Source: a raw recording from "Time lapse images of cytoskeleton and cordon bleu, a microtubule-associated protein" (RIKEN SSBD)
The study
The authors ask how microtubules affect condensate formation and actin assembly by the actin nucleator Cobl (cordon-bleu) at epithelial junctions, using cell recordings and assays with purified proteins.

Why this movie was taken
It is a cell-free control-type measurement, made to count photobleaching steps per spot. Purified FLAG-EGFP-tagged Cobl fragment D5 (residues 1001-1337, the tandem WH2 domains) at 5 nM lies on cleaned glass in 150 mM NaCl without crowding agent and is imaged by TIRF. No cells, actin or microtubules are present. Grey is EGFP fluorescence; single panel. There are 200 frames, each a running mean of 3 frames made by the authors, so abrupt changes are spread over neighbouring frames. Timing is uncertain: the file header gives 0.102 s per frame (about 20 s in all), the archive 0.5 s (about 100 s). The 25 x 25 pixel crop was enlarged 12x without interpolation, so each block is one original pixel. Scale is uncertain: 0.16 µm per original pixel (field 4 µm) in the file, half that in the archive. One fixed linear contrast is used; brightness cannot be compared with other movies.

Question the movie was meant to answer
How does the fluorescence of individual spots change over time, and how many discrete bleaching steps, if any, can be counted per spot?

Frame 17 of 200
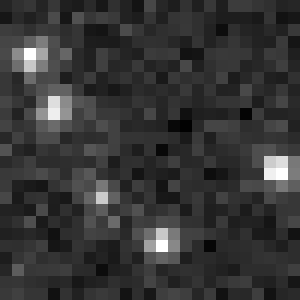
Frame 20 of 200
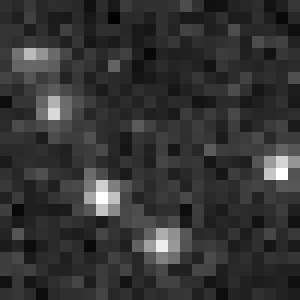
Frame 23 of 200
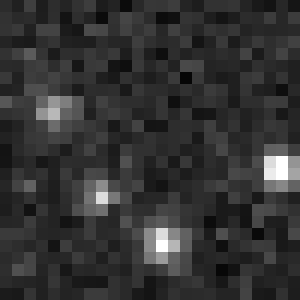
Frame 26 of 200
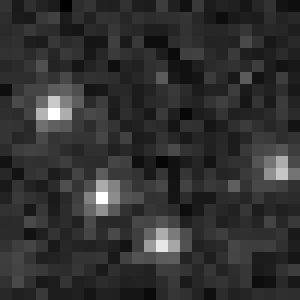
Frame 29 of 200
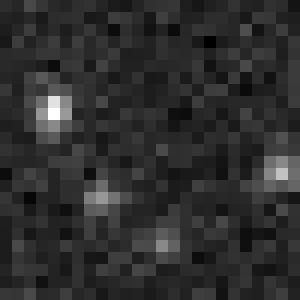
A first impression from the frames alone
One particle switches among bright, about half-bright and dark levels at one fixed site. The notes and frames show a dim start, an approximate doubling at 17-20, near-dark at 32, bright again at 35, a half-level at 40-46, near-dark at 80-86, bright at 87, dark at 93, bright again by 97-103 and dark after 112. Bleaching only removes signal, so step counting fails here. It returns to bright in single ramps, which would need two EGFPs to come back together. Inference: one EGFP with several emissive states, or a D5 tether that changes the tag's height or orientation. D5 is a tandem WH2 fragment, probably flexible without actin, so a moving tag is plausible.

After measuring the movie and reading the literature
One tagged Cobl fragment blinks before bleaching
One of six glowing protein spots goes dark for about six frames, comes back at the same place, probably dips again briefly and then goes out, which looks like ordinary blinking of its green fluorescent tag, although the cause was not tested.

What would settle the cause could not be run: there is no EGFP-only control, laser-power series, polarisation measurement or original raw file. What follows separates what is seen from what is inferred.

Seen: in 1 of 6 D5 spots the signal goes dark and returns before final loss near frame 112. Frames 80-85 are indistinguishable from the bleached level. Frames 93-94 are also dark, but two frames could occasionally be noise. Frames 30-34, which the first reader called near-dark, are clearly dim rather than dark. A flat noisy spot gives two such gaps in at most 2.1% of simulations. The centre agrees across the lit periods within errors of 0.03-0.08 pixel.

The averaging matters. Each frame is a running mean of three, which I could undo with small error. Most 'bright' plateaus turn out to be one strong frame spread over three; only 18-22 is sustained. Averaging cannot create the dark gap, since it fills gaps in. The authors' small crop may not be representative, so the count of 1 in 6 is not a rate for D5.

Discrete levels are not established. Two levels have the best BIC when noise is free, three when it is fixed low. A flat on state is disfavoured at about p 0.02, and the dim period at 30-34 also speaks against a pure on-off emitter. I keep these as evidence against the simplest account.

The first reader's reason for excluding two EGFPs, a single ramp to bright, fails: recovered returns pass through mid level. The last on level before loss is about 473, near half of the bright level, so two tags remain possible. Against that, two spots vanish in one step from about 800-890.

In the full-length movie, 1 of 4 non-overlapping spots also goes dark and returns. The behaviour is therefore not confined to the D5 fragment, although 8 of 10 non-overlapping spots across both movies show no clear gap.

Inferred: EGFP blinking is the best explanation (about 70%), then two unresolved tags (18%), tether or orientation changes (7%) and rebinding (4%). An instrument fault at 80-85 is unlikely, but the other five D5 spots had bleached by then and cannot serve as a control.

The record says only that the movies were made to count bleaching steps; the paper was not found. The nearest opened work, FluoroTensor, already treats mEGFP traces as noisy, variable and prone to switching back on, and fluorescent-protein blinking is well described. Nothing new in principle remains. The practical point is to count steps on unaveraged traces and to allow for reversible gaps.

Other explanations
1) Two EGFPs within one spot (dimer or two molecules), each blinking, about 0.18. For: levels 481 and 875 are near 1:2, the last on level before loss is about 473, 18-22 is high, and position cannot separate tags closer than about 0.1 px. Against: spots A and E disappear in one step from about 800-890, so 875 need not mean two tags. The first reader's objection, a single ramp to bright, fails because recovered returns pass through mid level.
2) Tether motion or tag reorientation, about 0.07. For: hints of unequal on levels and the dim period 30-34. Against: no shift of position and no clear width trend; a full gap also occurs in full-length Cobl. Not testable without polarisation or laser-power data.
3) Departure and rebinding by a new molecule, about 0.04. Against: same site within 0.03-0.08 px errors. For: spot F and full-length (3,18) show weak late signals, so some local revisits or flicker occur.
4) Instrument artefact, about 0.01 for the 80-85 gap: by then the other five D5 spots had bleached, so there is no lit comparison for that gap; steady background and unchanged position argue against it. At 30-34 B and F stayed lit, though F also lost brightness at about the same time.

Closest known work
Nearest: PMC10875188 (FluoroTensor), passages opened: bleaching-step counting with mEGFP and mCherry fusions; notes high noise and highly variable intensities, treats photo-blinking as an upward step when the fluorophore switches back on, and simulates mEGFP intensities from a cos-squared distribution. Same: reversible blinking and variable levels complicate step counting. Differs: not Cobl, and no dissection of this kind of trace.
PMC7536177, passages opened: repetitive on-off blinking of PS-CFP2 and mEOS3.2 with dark states. Same kind of event; other fluorescent proteins.
PMC8336786 (stepwise photobleaching of amyloid-beta), abstract only: same counting method, different molecule.
Blinking of single immobilised GFP is long-established knowledge (recalled, not found by these searches). What is left as new: only that this spot, in this dataset, blinks; no new principle.

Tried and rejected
Hidden-state fits with 1-4 levels: two against three depends on the assumed noise. Position and width against level: no shift. Common-mode correlation with other lit spots 0.02-0.42 and background 0.22: too weak to explain the trace, but not zero for spot E (0.42). Permutation tests: A, E, F and full-length (6,10) and (22,15) look like one noisy level; B rises slowly and full-length (15,10) drifts mildly. The detector at a 40% threshold adds 33-34 in D and 4-5 in B, but flat simulated traces also pass it often, so those are not counted. Dwell-time statistics not attempted: too few gaps.

